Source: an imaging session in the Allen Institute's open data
# The layer that fills the pauses: layer 4 of mouse visual cortex surges when the picture is missing

Layer 4 of the primary visual cortex is where signals from the eye arrive, by way of the thalamus. It should be the layer most tightly bound to the picture. Yet in this mouse, cells at that depth reached their highest average activity in a long train of images when one image failed to appear. Their signal climbed through the empty second to more than twice its peak during the usual image. The populations about 100 µm above and below changed far less.

The climb looks like surprise, but much of it seems to be a slow recovery from the preceding image. It is also one of several ways in which depth divided this cortex. Rare turns of the image were amplified in deep cells far more than in the middle of layer 2/3, and arousal pushed the shallowest and deepest cells in opposite directions.

## The circuit and the experiment

In the textbook circuit, layer 4 passes thalamic input up to layer 2/3, which talks to other cortical areas and to layer 5, a major output layer. The primary visual area, V1, feeds the neighbouring lateromedial area, LM, and receives feedback from it. Predictive theories propose that this circuit suppresses expected input and signals violations, particularly in layer 2/3.

The recording, from the Allen Institute's OpenScope project, followed 2,132 neurons for 73 minutes in one four-month-old male mouse. The calcium indicator jGCaMP8s was targeted to cell bodies and expressed in excitatory and inhibitory neurons alike, so the two cannot be told apart. Activity is given as percent change in fluorescence (ΔF/F), or as firing inferred from it.

Both areas were imaged about 9.5 times a second at four depths, near 60, 200, 310 and 400 µm, so even the "deep" cells lie only about halfway down the cortex. Layer names are inferred. The V1 plane at 306 µm, taken as layer 4, held small, dense cells like those above it and lay just over larger ones typical of layer 5. The LM plane at that depth held larger cells (17 µm across, against 14 µm) and may already touch layer 5. The shallowest planes probably graze the top of layer 2.

The mouse had no task and hardly ran: its wheel was nearly still 96% of the time. It watched drifting stripes, or gratings, each shown for 0.37 s and followed by 0.33 s of blank screen. In the 27-minute oddball block, one direction, the standard, appeared 2,134 times. Four rare events occurred 35 times each: a 45° turn, a 90° turn, a motionless grating and an omission. Mixed blocks before and after shuffled 14 directions, motionless gratings and omissions, with the same rhythm. Later blocks used back-to-back gratings, irregular pauses, continuous drift at varying speed, a movie, and small patches for mapping receptive fields.

Signals specific to grating direction appeared within about 0.1 s of onset, and 82% of cells distinguished among the 14 gratings.

## Layer 4 fills the gap

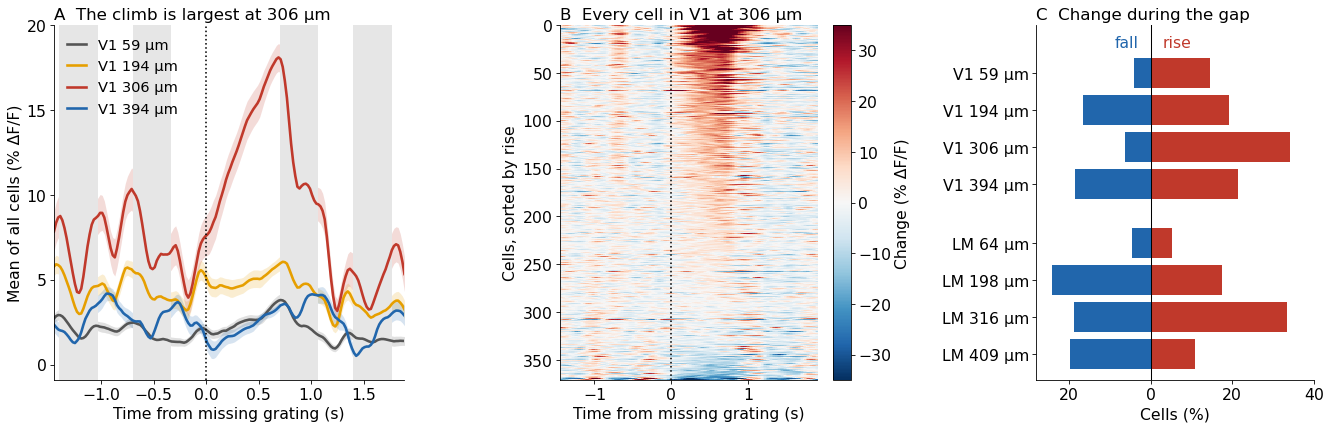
An omission leaves the screen blank for just over a second. During it, the mean signal of all 371 cells in V1 layer 4 rose to 18% ΔF/F (panel A; grey bands mark gratings). The same cells peaked at 8% for the standard, 9% and 12% for the turned gratings, and 14% for the motionless one. Averaged over the gap, their activity doubled. The plane above rose by only about a seventh, and the plane below did not rise. The shallowest plane gained 40%, from a low level.

The rise was widely shared (B). In layer 4, 35% of cells rose reliably and 6% fell. At 194 µm the split was 19% to 16%, and at 394 µm it was 21% to 19% (C). In these neighbouring layers, rises and falls largely cancel. LM had a milder version at 316 µm, with 34% rising, 19% falling and a net gain of about 60%. At 409 µm its signal halved.

In all, 446 neurons rose, fewer than a third of them in V1 layer 4, and I will call them gap cells. Randomly chosen ordinary trials picked out fewer than 1% of cells. Inferred firing gave lower counts but the same peak in depth: 23% in layer 4, against 8–10% in the other V1 planes. In proportional terms it set layer 4 apart less sharply, rising 2.2-fold there, 1.5-fold at 194 µm and about twofold at 59 µm.

Layer 4 rose on 32 of the 35 omissions, about equally early and late in the block, and just as much when the wheel was still. Arousal did not produce the rise, which was half as large when the pupil was wide. The cell bodies of layer 4 gap cells brightened more than three times as much as the surrounding tissue, so background glow does not explain it either.

Gap cells are otherwise ordinary visual neurons. They were tuned to gratings as often as the population as a whole, and within layer 4 they were scattered among the other cells without clear clustering.

## The climb is timed from the last image

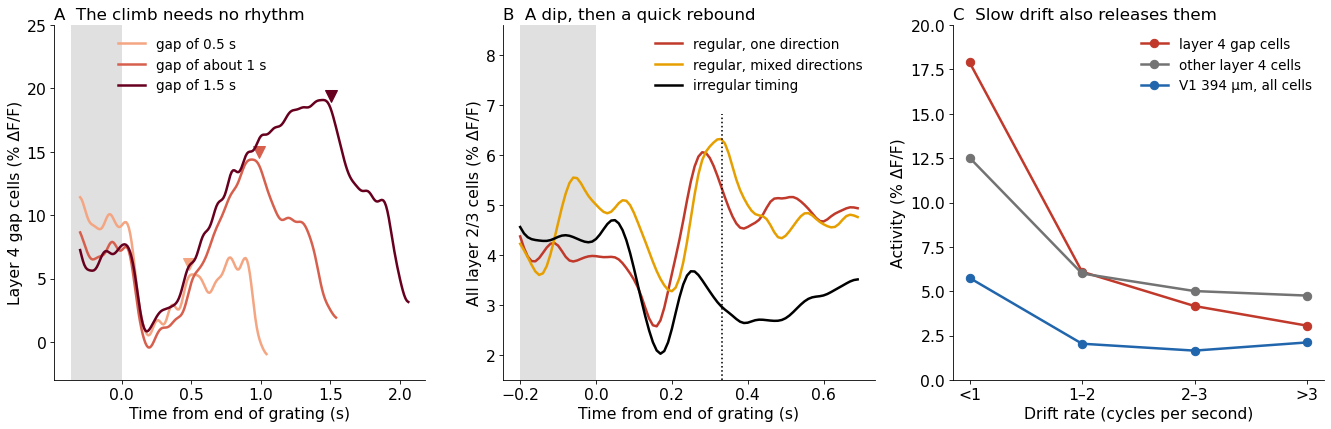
A cell that reports a broken expectation should wait until the image is due, and should have little to report when there is no schedule. Gap cells failed both tests. Their rise began about 0.2 s after the preceding grating ended, before the next was due. And in the block with irregular timing, about half of them rose reliably within the first second of a pause. In pauses of 1.5 s or more, 71% did, against 14% of other cells.

In that block, layer 4 gap cells followed one trajectory whatever the length of the pause (A; triangles mark the next grating). They fell to about 1% ΔF/F at 0.2 s, neared 12% at 0.75 s and reached about 20% at 1.4 s. The next grating cut the climb short. Across all cells, the size of the rise in irregular pauses correlated with its size in true omissions at 0.77.

Context still mattered. One second after the last grating, layer 4 gap cells stood at 31% in the oddball block, twice their level in an irregular pause. From trough to late gap, the whole layer 4 population rose by 9.9 percentage points in the oddball block, by 6.1 and 8.7 in the two mixed blocks, and by 4.5 with irregular timing, where it ended only a little above its peak during the grating. Expectation might supply the extra. But the irregular block also came later and delivered fewer gratings per second, which would leave less to rebound from.

The climb carried little memory of what had been shown. Gap cells reached 14% after their preferred orientation and 11% after the perpendicular one. During five minutes of later mapping, when the screen was almost empty, layer 4 gap cells fired at half their late-gap rate or less. The climb may therefore be an overshoot, although it had barely begun to subside in pauses of about two seconds.

Other work offers precedents. Electrical recordings show neurons in visual cortex and visual thalamus ramping between images and straight through an omission, without a break at the expected time (Nitzan and Buzsáki, 2025). A flashed grating can also evoke a delayed reactivation of V1 lasting about two seconds, although that response is orientation selective (Funayama and colleagues, 2015). What stands out here is how much larger the climb is at one depth.

## Slow drift releases the same cells

Gap cells did not need a blank screen. In the block of continuous drift, the stripes stayed visible while their speed wandered. Layer 4 gap cells averaged 3% ΔF/F when more than three stripe cycles passed per second, and 18% when fewer than one did (C above). Other cells shared the effect more weakly: the rest of layer 4 went from 5% to 13%, and the plane below from 2% to 6%.

The slowest drift amounted to only 13 seconds, spread over 24 episodes. Across the whole block, however, layer 4 followed speed with a correlation of −0.27, where chance stayed within about ±0.08. LM at 316 µm, the other plane rich in gap cells, followed it almost as closely.

The cells may simply prefer slow motion, but one mechanism could cover both pauses and slowdowns. Fast, full-screen motion may hold these cells down, through local inhibition or by reducing a steady thalamic input, and they overshoot when it stops. There is a known input with suitable properties: a thalamic rhythm near 60 Hz that is strongest in layer 4 and is suppressed by contrast (Saleem and colleagues, 2017). The link is a guess, since the thalamus was not recorded.

## Each ending brings a dip and a quick rebound

The slow climb is preceded by a faster event that spans both areas. When a standard grating ended, the mean signal of all cells fell from 4.4% to 2.0% ΔF/F. In seven of the eight planes, the trough came 0.16–0.18 s after the end. Then 56% of all cells rebounded. The rebound was especially crisp in layer 2/3, where it peaked at 0.28 s, and slightly later in the mixed blocks (B above).

That peak comes just before the next grating is due, at the dotted line, and could be mistaken for anticipation. With irregular timing, however, it came at nearly the same moment, 0.26 s. As with the climb, its size did depend on context: 2.1 percentage points with irregular timing, against 3.4–4.3 in the regular blocks.

Abrupt changes of contrast in either direction seem to cause the dip. When a blank of 0.27 s interrupted back-to-back gratings, layer 4 dropped to about zero twice, once after the stripes vanished and once after they returned. A mere change of direction took it down only to about 6%. A likely explanation is that a step in contrast across the whole screen recruits a brief, widespread wave of inhibition. Calcium signals cannot separate this from a sudden loss of excitation.

## Two thousand repetitions leave no deficit

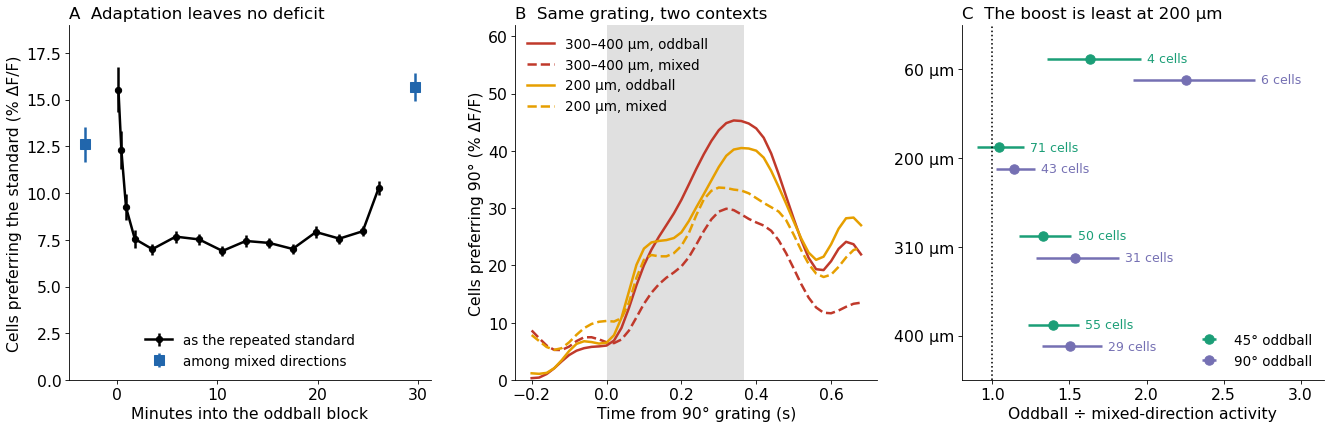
The 278 cells that preferred the standard, identified in a separate block, adapted when the oddball block began. Their activity fell from 15.5% ΔF/F over the first 20 presentations to 7.5%, with a time constant near 30 s (A). Cells preferring distant orientations also lost about a quarter. The next 24 minutes of repetition brought no further depression.

Once the directions were mixed again, the cells preferring the standard answered it at 15.7%, above the 12.6% they had given before the oddball block. It is tempting to read this as learning, because daily exposure to a grating is known to strengthen the field potential it evokes. That plasticity takes hours to emerge, however, and calcium responses in layer 4 cell bodies shrink with it (Kim and colleagues, 2020).

Here the gain was also not unique to the standard. For cells chosen evenly from both mixed blocks, it was 23%. Of the 11 directions never shown in the oddball block, seven changed little, but four gained 20–50%, among them the standard's reverse. Gaze and pupil size both differed between the two blocks and could account for this. The firm result is that adaptation set in within a minute or so and reversed completely, as short-term synaptic depression or a slow adaptation current would.

## Turned gratings are amplified least in mid layer 2/3

Cells that preferred a turned grating answered it more strongly as an oddball than in the mixed blocks, where it was four times as common and broke no pattern (B and C above). At 300–400 µm, their activity was 1.36 times greater for the 45° turn and 1.52 times greater for the 90° turn. At 200 µm the factors were only 1.04 and 1.14, and the first was indistinguishable from no change. Inferred firing gave larger factors in the same order, 1.6–1.8 deep and 1.2–1.3 at 200 µm. One small group did not fit: the 12 V1 layer 4 cells preferring 45° gained no more than the cells above them.

Near 60 µm the boost returned. Only ten cells there preferred these gratings, but they gained the most. The whole population at that depth was about 50% more active for the 90° oddball than for its control, much like the deep populations.

The profile did not extend to the motionless grating. Cells preferring it gained about 1.4-fold at both 200 and 310 µm, and nothing at 400 µm.

Turned oddballs largely amplified the cells that already coded for the grating. The pattern of activity across cells was nearly the same in both contexts, with correlations of 0.89 and 0.93. Neither the pupil nor the wheel reacted reliably.

Their weak boost at 200 µm is unexpected. Electrode recordings in V1 have placed the extra response to oddballs mainly in layer 2/3 (Gallimore, Ricci and Hamm, 2023, preprint). One possibility is that feedback arriving in layer 1 reaches both the shallowest cells and the dendritic tufts of deep ones.

A duller possibility is that the mixed blocks, which contain many similar orientations, keep deep cells partly adapted. The oddball advantage survived comparison with control trials that had no similar orientation in the preceding three presentations. But adaptation that builds over 30 s could outlast that interval, so the boost is not proof of a prediction error.

## Arousal quiets shallow cells and drives deep ones

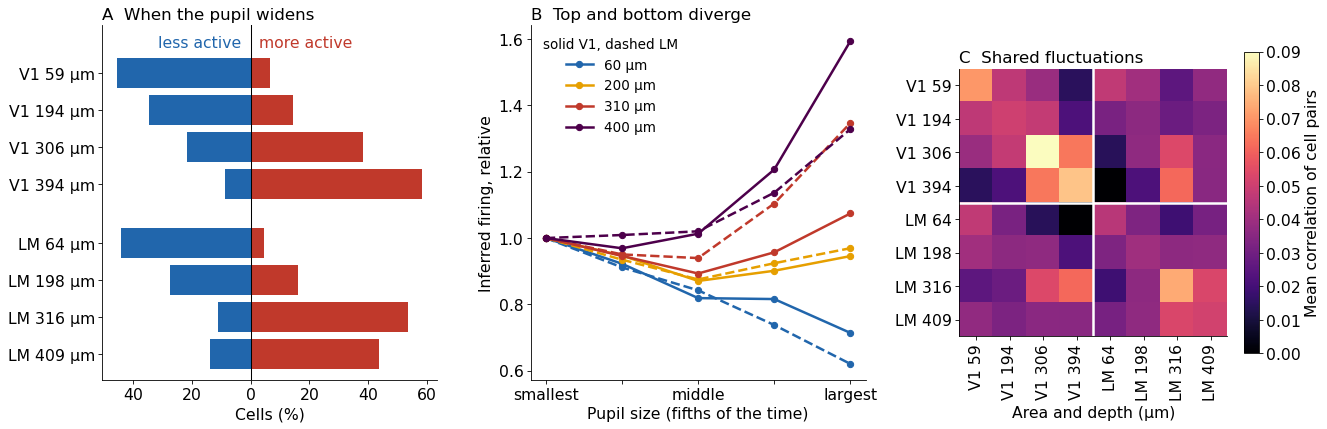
Although the mouse barely ran, its pupil widened and narrowed, a standard sign of changing arousal. Over the 45 minutes with good eye tracking, the effect on cells reversed with depth (A). At 59 µm in V1, 45% of cells became less active as the pupil widened and 6% became more active. At 394 µm, 9% became less active and 58% more. LM repeated the pattern, with 44% suppressed at 64 µm and 43% activated at 409 µm.

From the smallest pupils to the largest, inferred firing in the shallowest planes fell by 29% in V1 and 38% in LM. In the deepest it rose by 59% and 33% (B), yet the direction-specific part of the visual response grew by only about 10% or less. Arousal there mostly added activity without regard to the stimulus.

Individual cells kept their relation to the pupil across the two halves of the oddball block, with a correlation of 0.79. The reversal persisted, more weakly, when periods of wheel movement were left out. Shallow cells were suppressed even when no recorded deep cell lay beneath them, which argues against leakage between imaging planes. The surrounding tissue showed the same gradient, so blood flow or slight tissue movement may contribute.

Arousal is known to hyperpolarise V1 and LM in voltage imaging of the cortical surface, in V1 after an initial depolarisation (Shimaoka, Harris and Carandini, 2018). In auditory cortex, layer 5 can suppress the upper layers (Onodera and Kato, 2022). A plausible guess is that neuromodulators excite the deep cells here, and these in turn recruit inhibition above.

## In V1, depth separates cells more than distance does

Across identical standard gratings, pairs of cells fluctuated together weakly. Within a plane, the correlation declined only gently with distance, from 0.075 at 20–40 µm to 0.056 beyond 320 µm.

A similar distance in depth mattered much more (C). The shallowest V1 cells correlated at just 0.015 with cells 335 µm beneath them. They correlated three times as strongly, at 0.047, with the shallowest cells of LM, a different area. The deepest V1 cells likewise had close partners in LM, at 316 µm, with a correlation of 0.062. The split was weaker within LM, whose shallowest and deepest cells correlated at 0.031.

Much of this arrangement reflects arousal. With pupil and wheel movement accounted for, the contrast for shallow V1 cells shrank to 0.032 across areas against 0.022 down the column. Shared inputs that address particular layers in both areas are therefore a likelier cause than direct connections between the paired cells.

## What this session suggests

In this quiet mouse, the blank between images was an active period. Each ending set off a dip, a quick rebound and, most strongly in V1 layer 4, a climb lasting more than a second. An omission let that sequence run long enough to be seen.

All of this comes from one animal, with one field of view per depth and area. Whether layer 4 fills the pauses in other mice, or in a running one, remains open. Recording its thalamic input during the same pauses would show whether the climb is inherited or made in the cortex.

